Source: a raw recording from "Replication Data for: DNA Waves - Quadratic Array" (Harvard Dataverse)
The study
Cell-free polymer physics. Purified, stained DNA solutions are driven by pressure through a square array of fixed micropillars and filmed. DNA length (1 to about 166 kbp), concentration, buffer and pressure vary between recordings. Nothing is alive or enzymatically active.

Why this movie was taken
It is one condition of that collection, at the shortest DNA length; the other 1 kbp recordings listed with it are at 100, 200, 500 and 1000 mbar. It was not chosen for what it shows and may be uneventful. The buffer contains beta-mercaptoethanol (inferred 3%). Single-channel widefield fluorescence: grey is DNA-bound dye (YOYO-1 per the paper), and brightness roughly follows local DNA amount and illumination. Pillars (pitch about 18 µm) and walls are dark; they are not cells. About 1.60 µm/pixel (inferred). 225 frames, 42.1 ms apart, 25.26 to 34.69 s into a 60 s recording; each averages two raw frames (exposure 19 ms). Pressure on/off times and flow direction are not recorded; fluid may pass several pillars between frames. Single molecules are not resolved. Contrast is fixed within this movie (gamma 0.8) and not comparable with others.

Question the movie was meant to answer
How is DNA fluorescence distributed between the pillars at this DNA length, concentration and pressure, and does it change over time or stay the same?

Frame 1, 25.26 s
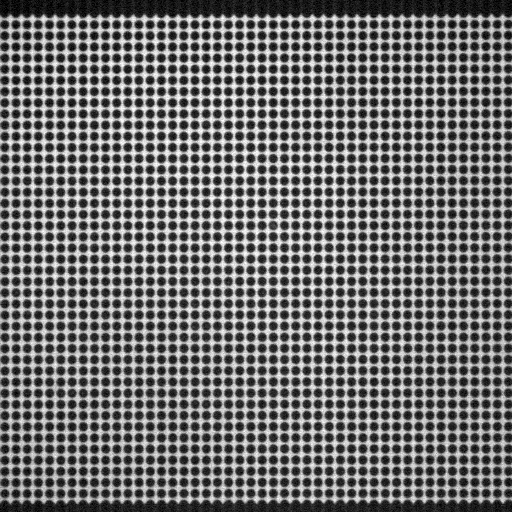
The system is a solution of purified 1 kbp DNA held in, and presumably pushed through, a square lattice of fixed pillars between two side walls. Each double helix is about 340 nm long, only some seven persistence lengths, so it behaves as a semiflexible coil roughly 0.06 µm in radius, far smaller than the gaps. At 422 ng/µL I estimate a few hundred molecules per cubic micrometre, below or near the concentration where coils begin to overlap. Bound YOYO-1 reports local DNA amount, not individual molecules.

Flow between pillars shears and stretches polymers. In related quadratic arrays, long, overlapping DNA forms vortices, DNA-poor zones between pillars and travelling concentration waves (PMC10893274), probably because it stores elastic stress. These short molecules should relax in about a millisecond or less, so they probably recoil before much stress builds up. The recording tests whether any pattern forms at 50 mbar.

At this moment the DNA repeats alike from one unit cell to the next, with no bands, depleted wakes or accumulations beside pillars. The narrow gaps look about a quarter dimmer than the junctions, which is what optical blur of a few micrometres would do to an even solution. Slight broad shading is probably uneven illumination. One pillar near the centre carries a faint bright streak, perhaps DNA on or above it or a pillar defect. A uniform solution hides its own motion, so this frame cannot show whether it is flowing.

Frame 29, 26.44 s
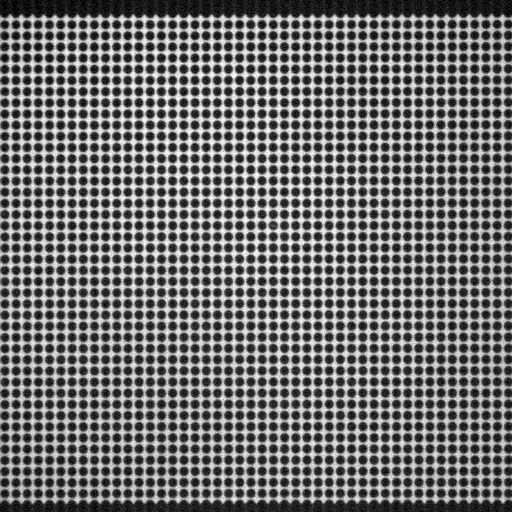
The DNA solution stayed uniform over these 1.2 s: YOYO-1 signal still repeats from one unit cell to the next, and no band, wake or vortex-like pattern appeared and passed through. Averaged over patches about three pillars wide, the signal varies by only about 0.3% over this interval, no more than detection noise gives. A broad concentration wave would have shown as uneven DNA in at least some snapshots, although fine structure moving fast could blur within an exposure. Its absence favours a solution without detectable large-scale elastic organisation over this interval. That fits the estimated millisecond relaxation, since many relaxation times have elapsed. Diffusion probably helps too: a free 1 kbp molecule, at several µm²/s, could wander a few micrometres in a second, about a gap's width, blurring weak local differences.

Overall brightness shows no clear loss, so bleaching is either slow or offset by fresh DNA arriving; this cannot distinguish flow from rest. The faintly brighter pillar near the centre kept its place, making a fixed defect or stuck DNA likelier than a passing aggregate.

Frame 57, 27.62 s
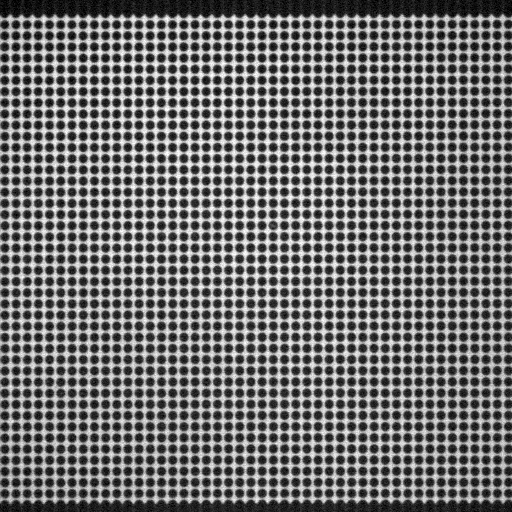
The DNA solution did not visibly change: over this second interval of about 1.2 s, stained DNA still fills the junctions and gaps evenly from one side wall to the other, and even the area with the largest differences shows only frame-to-frame flicker. Nor does DNA build up around pillars or along the walls, so there is no sign of progressive sticking or trapping. The faintly brighter pillar near the centre is unchanged, again like a fixed feature.

The likely reason is a mismatch of rates. For molecules that relax in about a millisecond or less, shear would have to reach a thousand per second or more to keep them stretched; across gaps of about 4 µm, as in sister devices of similar pitch (PMC10893274), that means speeds of probably millimetres per second. Whether 50 mbar drives such flow here is unknown, so the steady uniformity fits either weakly deformed DNA flowing through or a solution at rest.

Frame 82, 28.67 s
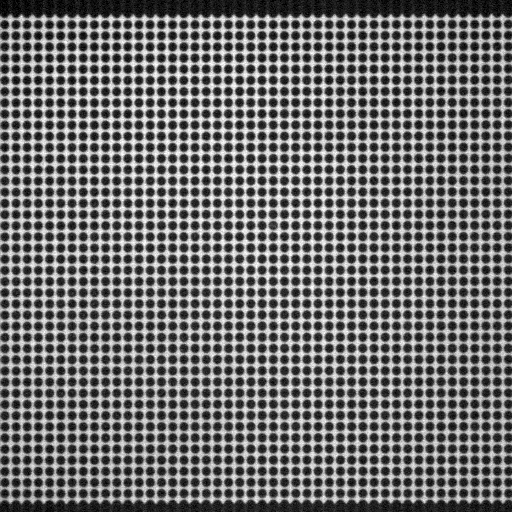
The DNA solution again did not visibly change over this 1.05 s: YOYO-1 signal remains even from junction to junction and wall to wall, and the small differences are no larger than frame-to-frame flicker. The faintly bright pillar near the centre is still in place.

Speed limits what this evenness can exclude. Each frame combines about 40 ms, so at 1 mm/s the solution would travel about 40 µm, roughly two pillar spacings, and finer structure carried along with it would smear out. What the steady uniformity does argue against is slow or broad waves and stationary depleted or enriched zones around pillars.

This remains what I would expect if short coils slip past one another and recoil before stress accumulates. Long-lived entanglements are unlikely in molecules of about seven persistence lengths near or below overlap, though a resting solution would look the same.

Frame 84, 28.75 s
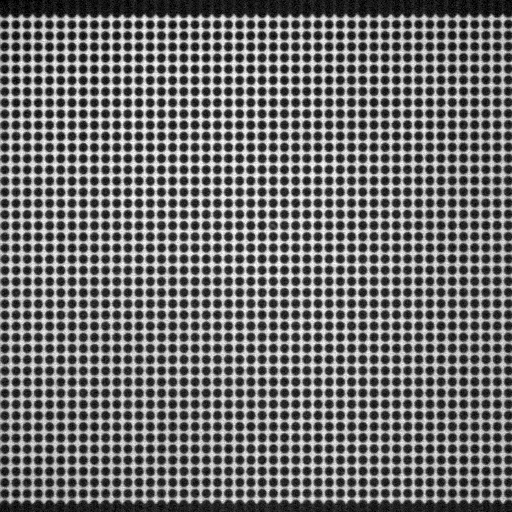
The DNA solution did not visibly change over these 84 ms: stained DNA fills junctions and gaps evenly in successive frames, and no patch of higher or lower YOYO-1 signal travels from one pillar row to the next.

The short interval adds one point. At an assumed several µm²/s, a 1 kbp molecule diffuses only about 1 to 1.5 µm in this time, less than a pixel. Diffusion therefore could not have erased a difference several pillars wide between these frames, so flow was probably not producing such differences here, though fast-moving fine structure could still blur within an exposure.

The remaining grain changes at random between frames and is probably mostly detection noise. At a few hundred molecules per µm³, each pixel likely samples a thousand or more, so chance variation in molecule number should be only a few percent or less. Whether the DNA is flowing remains undecided.

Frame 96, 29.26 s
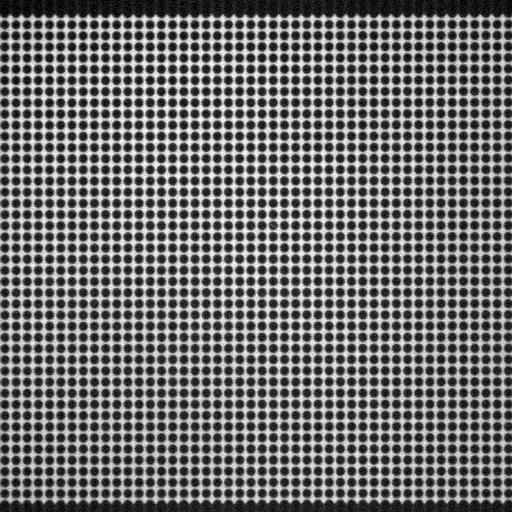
The DNA solution did not visibly change over this half second: YOYO-1 signal stays even across junctions, gaps and the width of the array, and no enriched or depleted region appears or moves, even where the differences are largest. The faintly bright pillar near the centre is also still in place.

The buffer and the length of the molecules may help explain why no pattern forms. At 5x TE, the ions probably screen the DNA's charge beyond about 1 to 2 nm, a small distance beside the roughly 0.06 µm coil radius. Neighbouring molecules should therefore interact mainly by brief contact rather than long-range repulsion, and with only about seven persistence lengths each they have little length to entangle. In related arrays, waves did not form when the DNA was shorter than the spacing between pillar rows (PMC10893274); at 0.34 µm against 18 µm, these molecules are far below that limit. This is an inference from other work; the frames show only that the distribution stays uniform, and they still do not reveal whether the solution is flowing.

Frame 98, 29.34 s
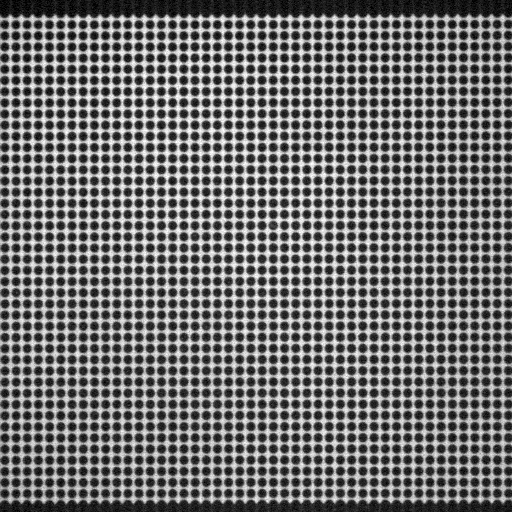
The DNA solution did not visibly change over these 84 ms: YOYO-1 signal keeps the same repeating pattern in successive frames, with no enriched or depleted patch moving between pillar rows. The pillar near the centre looks slightly fainter at the end, but the difference is no larger than frame-to-frame flicker, so it is not evidence that stuck DNA came loose.

Osmotic pressure may help slightly to keep the solution even. Packing more coils into one place costs osmotic pressure, so neighbours push apart and collective spreading should be somewhat faster than the wandering of a single molecule. Below overlap, where I estimate this solution to be, that help should be weak. Over 84 ms, spreading would smooth only differences of a micrometre or two. The uniformity across many pillars therefore more likely means that no large difference formed, whether the DNA is flowing or at rest.

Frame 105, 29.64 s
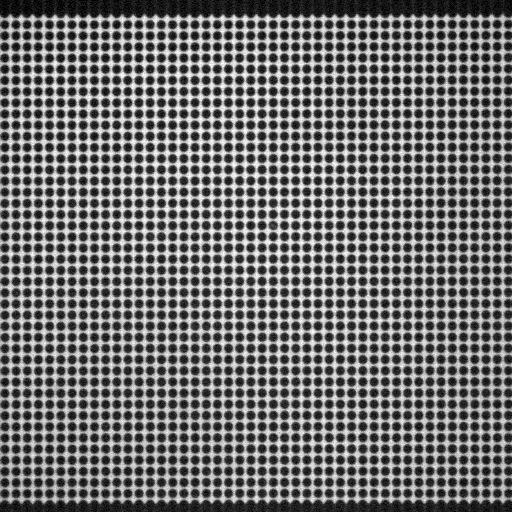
The DNA solution did not visibly change over this 0.3 s: YOYO-1 signal remains even from junction to junction and wall to wall, and no enriched or depleted patch forms or drifts. The pillar near the centre looks slightly brighter again, which supports the earlier view that its dimming was flicker and that no stuck DNA came loose.

Overall signal also holds steady to within about half a percent, and the buffer may contribute. In other YOYO-1 work, 3% beta-mercaptoethanol is added as an oxygen scavenger to suppress light-driven nicking of the DNA (PMC3799460), and it probably slows bleaching too. If it does so here, the molecules probably stay near full length and brightness, so the signal remains a fair report of DNA amount. Modest cutting would be invisible, though, because fragments stay dyed and would spread just as evenly. Fresh DNA arriving by flow could also keep the brightness constant, so flow remains undecided.

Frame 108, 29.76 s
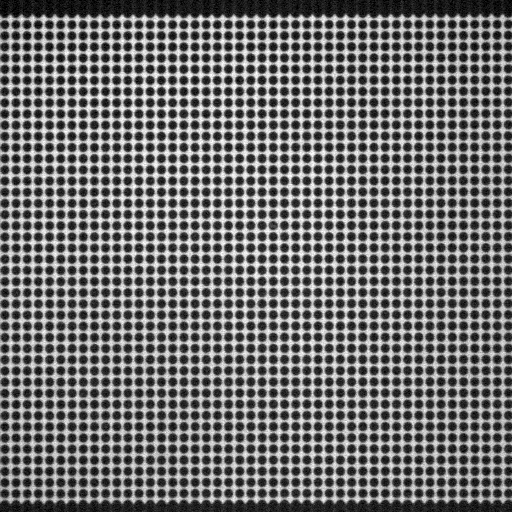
The DNA solution did not visibly change over these 0.13 s: YOYO-1 signal stays even across junctions and gaps, with no enriched or depleted patch carried between pillar rows. The pillar near the centre looks slightly fainter again, within its earlier flicker.

The coils are probably less crowded than the high mass of DNA suggests. For seven persistence lengths, a worm-like chain gives a radius of gyration near 0.06 µm, so 422 ng/µL is about 0.4 times overlap by the usual definition. Dye should change this little: at one YOYO-1 per 50 base pairs, as in sister experiments (PMC10893274), and about 0.5 nm per dye (PMC3799460), each molecule lengthens by only some 3%. The same mass of the long λ DNA used in related work lies about four times above overlap.

Most coils should therefore still have some room of their own, touching neighbours in passing rather than interpenetrating. That leaves less basis for the shared elastic stress proposed to drive waves in long DNA. The persistent uniformity fits this view, but a resting solution would fit equally well.

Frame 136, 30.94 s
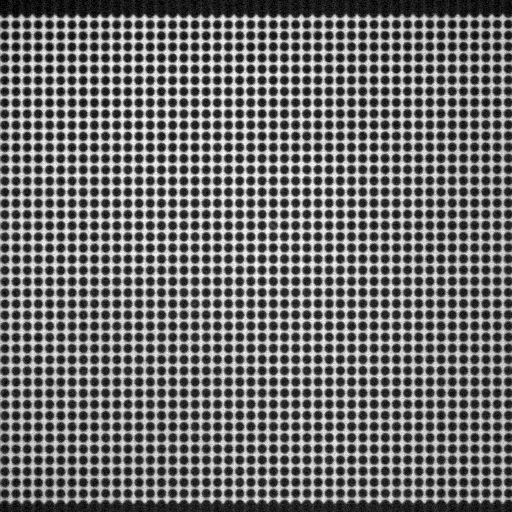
The DNA solution did not visibly change over these 1.2 s: YOYO-1 signal stays even through junctions and gaps, no enriched or depleted region lasts or drifts between pillar rows, and the pillar near the centre stays faintly bright, as before.

The pillar surfaces also gain no visible rim of DNA, so the molecules are not sticking in detectable amounts. DNA's backbone is negatively charged, and the pillars probably are too if they are silicone, as in sister devices (PMC10893274), whose surface is usually oxidised before use. Salt would limit that repulsion to a few nanometres, but it could still discourage contact. Coils also lose freedom to bend close to a wall, which should leave a layer of reduced DNA roughly one coil radius thick, about 0.06 µm. That is far too thin to resolve here, so the evenness rules out only broader depleted zones around pillars. Neither effect depends on flow, which remains undecided.

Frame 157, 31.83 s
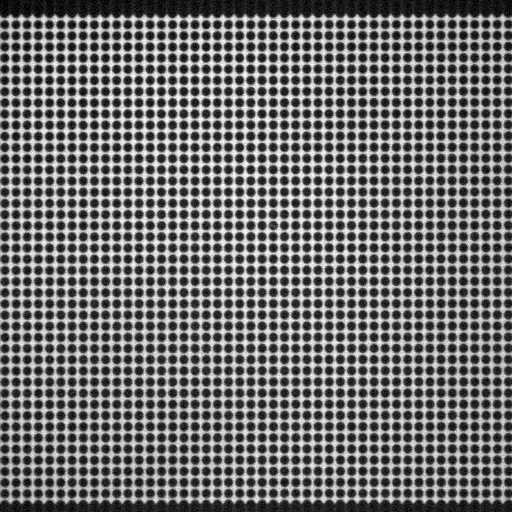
The DNA solution did not visibly change over these 0.9 s: YOYO-1 signal stays even through junctions and gaps, and the small differences come and go as grain without building up or drifting between pillar rows. The pillar near the centre remains faintly bright.

This steadiness describes where the DNA is, not what shape it takes. YOYO-1 sits between base pairs, so a molecule that is stretched or tilted by shear carries the same dye as a coiled one and, without polarisation-sensitive detection, should look nearly equally bright. Flow could therefore be briefly aligning molecules in the narrow gaps, with recoil in the junctions, while the amount of DNA per volume stays constant. The frames do not test that. They show only that any such deformation, if it occurs, is not redistributing DNA on a visible scale, and a resting solution remains possible.

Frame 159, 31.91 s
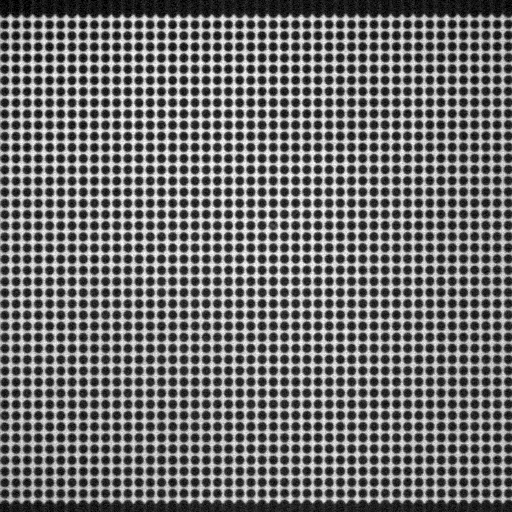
The DNA solution did not visibly change over these 84 ms: YOYO-1 signal stays even through junctions and gaps, the grain differs at random from frame to frame, and no patch passes between pillar rows. The pillar near the centre is still faintly bright.

If the solution is flowing, each molecule probably forgets one pillar before it meets the next. A coil of about 0.06 µm radius diffusing at several µm²/s should relax in roughly a millisecond or less, whereas at an assumed 1 mm/s it would take about 18 ms to cross one 18 µm pitch. Carrying stretch from pillar to pillar, which could let stress accumulate along the array as proposed for long DNA, would then need speeds nearer 20 mm/s. The uniformity fits that lack of memory but does not show it, since the speed is unknown and a resting solution would look the same.

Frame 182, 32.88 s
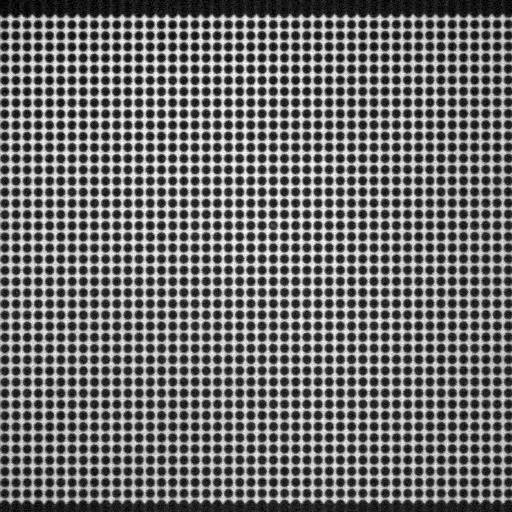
The DNA solution did not visibly change over this second: YOYO-1 signal stays even through junctions and gaps and between the side walls, no enriched or depleted patch persists or drifts, and the pillar near the centre remains faintly bright.

Diffusion cannot be what keeps the whole array even. At several µm²/s, a 1 kbp molecule wanders only about 10 µm in the 7.6 s seen so far, less than one pitch, and crossing the roughly 0.8 mm array would take many hours. The solution therefore probably entered well mixed and has stayed so. Flow alone would not undo this, because an incompressible liquid carrying evenly spread molecules around pillars cannot concentrate them. That requires molecules to move relative to the solvent, as when stress drives long, stretched chains across streamlines. These frames show no visible sign of such migration, but a resting solution would show none either.

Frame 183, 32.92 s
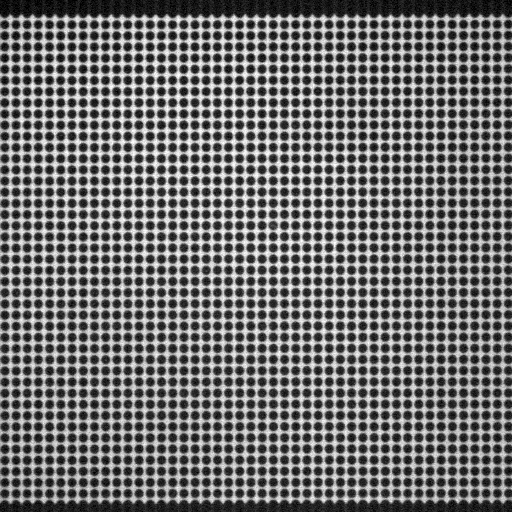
The DNA solution did not visibly change over these 42 ms: YOYO-1 signal keeps the same repeating pattern, the differences are grain, and the pillar near the centre is slightly fainter but within its earlier flicker. At an assumed 1 mm/s, a variation many pillars broad would move only about two pitches between these frames and should still be recognisable, yet none is seen.

The solution is probably also only slightly thicker than its buffer. If 1 kbp DNA adds viscosity at roughly 0.5 mL/mg, a value I am assuming, 0.42 mg/mL should raise viscosity by roughly a quarter. By this measure the DNA is at about 0.2 times overlap, lower still than the coil size suggests. If it is flowing, the solvent probably carries most of the stress, leaving little to drive DNA into bands. A resting solution would look the same.

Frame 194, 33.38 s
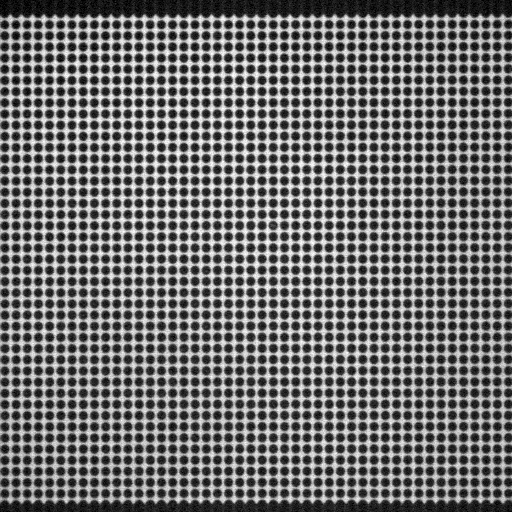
The DNA solution did not visibly change over this half second: YOYO-1 signal stays even through junctions and gaps and between the side walls. The remaining differences are grain that neither persists nor moves between pillar rows, and the pillar near the centre is still faintly bright.

This evenness has a limit not mentioned so far. Widefield imaging adds up light through much of the channel's depth, so each junction reports the total DNA in a column of liquid. If molecules shifted toward or away from the floor and roof, that total could stay nearly the same and the shift would go unseen. In other confined flows, long chains migrate away from walls when shear stretches them; coils this short and quick to recoil should do so only weakly, if at all. The frames therefore support uniformity across the array, not through its depth, and still cannot separate flow from rest.

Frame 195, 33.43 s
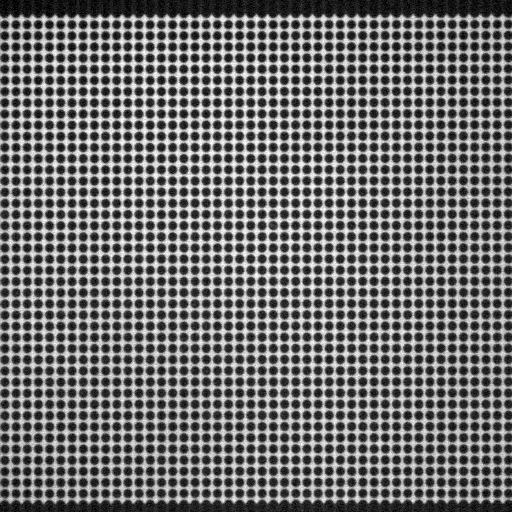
The DNA solution did not visibly change over these 42 ms: YOYO-1 signal still fills junctions and gaps evenly from wall to wall, and the differences are grain that does not carry over between frames. The pillar near the centre is slightly fainter, within its earlier flicker.

How much this long evenness tells us depends on the undecided flow. At an assumed 1 mm/s, the 8.2 s seen so far would have replaced the liquid in this roughly 0.8 mm stretch of array about ten times. The uniformity would then cover many batches of molecules, each having already passed pillars upstream, and would argue that short DNA crosses the array without building visible bands. If the solution is at rest, the same molecules have simply been watched repeatedly, and their response to the pillars has not been tested at all.

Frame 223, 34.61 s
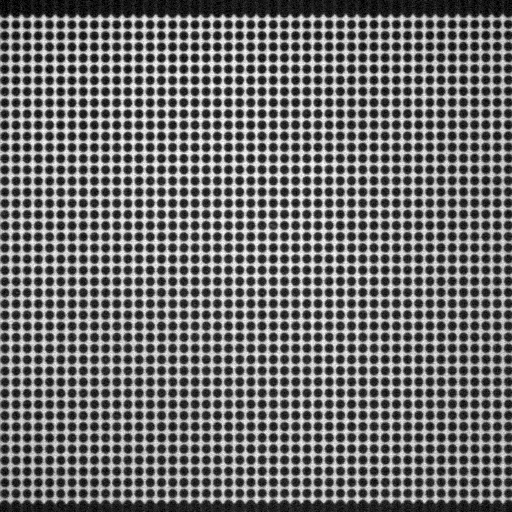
The DNA solution did not visibly change over these 1.2 s: YOYO-1 signal stays even through junctions and gaps from wall to wall, no enriched or depleted patch lasts or moves between pillar rows, and the pillar near the centre is still faintly bright. The evenness now spans 9.35 s with no slow build-up; overall signal has drifted down by only about 0.3%, equally in junctions and gaps, which slow bleaching or a drifting lamp could explain.

If the solution is flowing at an assumed 1 mm/s, shear in the gaps would be several hundred per second. With relaxation of perhaps 0.1 to 0.5 ms, that makes shear rate times relaxation time only about 0.1 to 0.4, so coils would be at most slightly deformed. In long λ DNA driven through arrays of triangular pillars, waves appeared only when a similar ratio, flow rate per pitch times relaxation time, passed about 100 (PMC10603618). Flow in so thin a liquid should rise roughly in proportion to pressure, so 1000 mbar could begin to stretch these coils yet still fall far short of that. At 50 mbar, uniformity is the expected outcome, but a resting solution would look the same.

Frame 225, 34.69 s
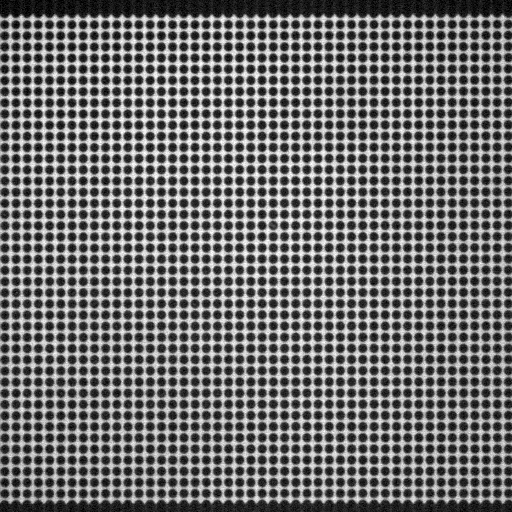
The DNA solution did not visibly change over these last 84 ms: YOYO-1 signal still fills junctions and gaps evenly from wall to wall, the grain changes at random, and the pillar near the centre remains faintly bright.

That answers the question for this recording: over 9.4 s, 1 kbp DNA stayed evenly spread between the pillars, with no visible waves, depleted zones, accumulation or net loss. The likeliest reason is that short, barely overlapping coils recoil too quickly and entangle too little to store the stress that organises long DNA in related work. Fine structure blurred within an exposure, or shifts through the channel's depth, could still have escaped notice.

The frames never showed whether liquid was moving, so they do not prove that flow leaves this DNA undisturbed. Tracer beads, or a visible concentration front when pressure is switched, would settle that.

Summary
The system is purified 1 kbp DNA in buffer, filling a square lattice of fixed pillars, with YOYO-1 reporting local DNA amount. Each molecule is a short, semiflexible coil, probably about 0.06 µm in radius and at roughly 0.2 to 0.4 times the concentration where coils overlap. In related work, long, overlapping DNA in such arrays forms vortices and concentration waves, but DNA shorter than the spacing between pillar rows does not form waves (PMC10893274). Molecules of 0.34 µm, in an 18 µm lattice, should recoil in about a millisecond or less and hardly entangle, so any flow probably builds little stress.

From 25.26 to 34.69 s the solution did not visibly change. DNA repeated alike from one unit cell to the next and from wall to wall, with no bands, depleted wakes or build-up on pillars, and overall signal fell by only about 0.3%. One pillar near the centre stayed faintly bright. The frames never showed whether the liquid was moving, so the evenness fits either weakly deformed DNA flowing through or a solution at rest.

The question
DNA is spread evenly across the array, and its distribution stays the same for 9.4 s. Averaged over patches about three pillars wide, the signal varies by 0.3% between frames, which detection noise accounts for, and a travelling broad wave of even 0.2% would have stood out. The frames at 25.26, 28.75, 30.94, 32.92 and 34.69 s show the same repeating pattern, and close pairs such as 28.67 and 28.75 s show no patch moving between pillar rows. Junctions look brighter than narrow gaps, as blur from the dark pillars would make them.

The movie answers the descriptive question clearly for slow or broad patterns. It answers only partly for fine, fast structure, which could blur within a frame, and for shifts through the depth. It cannot show what 50 mbar does, because flow was not confirmed. The 1 kbp recordings at 100 and 200 mbar are just as even, and those at 500 and 1000 mbar add only faint, slow, broad drifts rather than travelling waves. That suggests short DNA forms no waves even when driven harder, if pressure was indeed applied.

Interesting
First, the gaps have about 70 to 76% of the junctions' brightness once the pillar background is removed. Blur of about 2 µm over an evenly filled lattice predicts close to this. The ratio is the same at 100, 200 and 1000 mbar. The gaps in line with the channel are slightly brighter than those beside pillars, the opposite of the DNA-poor zones long DNA leaves between pillars along the flow. Real depletion is therefore unlikely, though a layer one coil radius thick would be too thin to see. Filling the same array with a small free dye would test this.

Second, one pillar near the centre carries a faint bright streak. The same pillar is equally bright in the recordings at 100, 200 and 1000 mbar. I am confident that it is fixed, but not whether it is stuck DNA or a defect. Focusing through its height, then rinsing with buffer or DNase, would test for DNA.

Third, YOYO-1 signal falls by only about 0.03% per second, equally in junctions and gaps. Beta-mercaptoethanol may protect the dye, or flow may replace bleached molecules; confidence in either is low, because the fall is absent at 100 mbar but present at 200 mbar and so does not follow pressure simply. Measuring intensity with pressure off, with and without beta-mercaptoethanol, would tell, and a bleached spot would reveal flow directly if it were carried downstream.

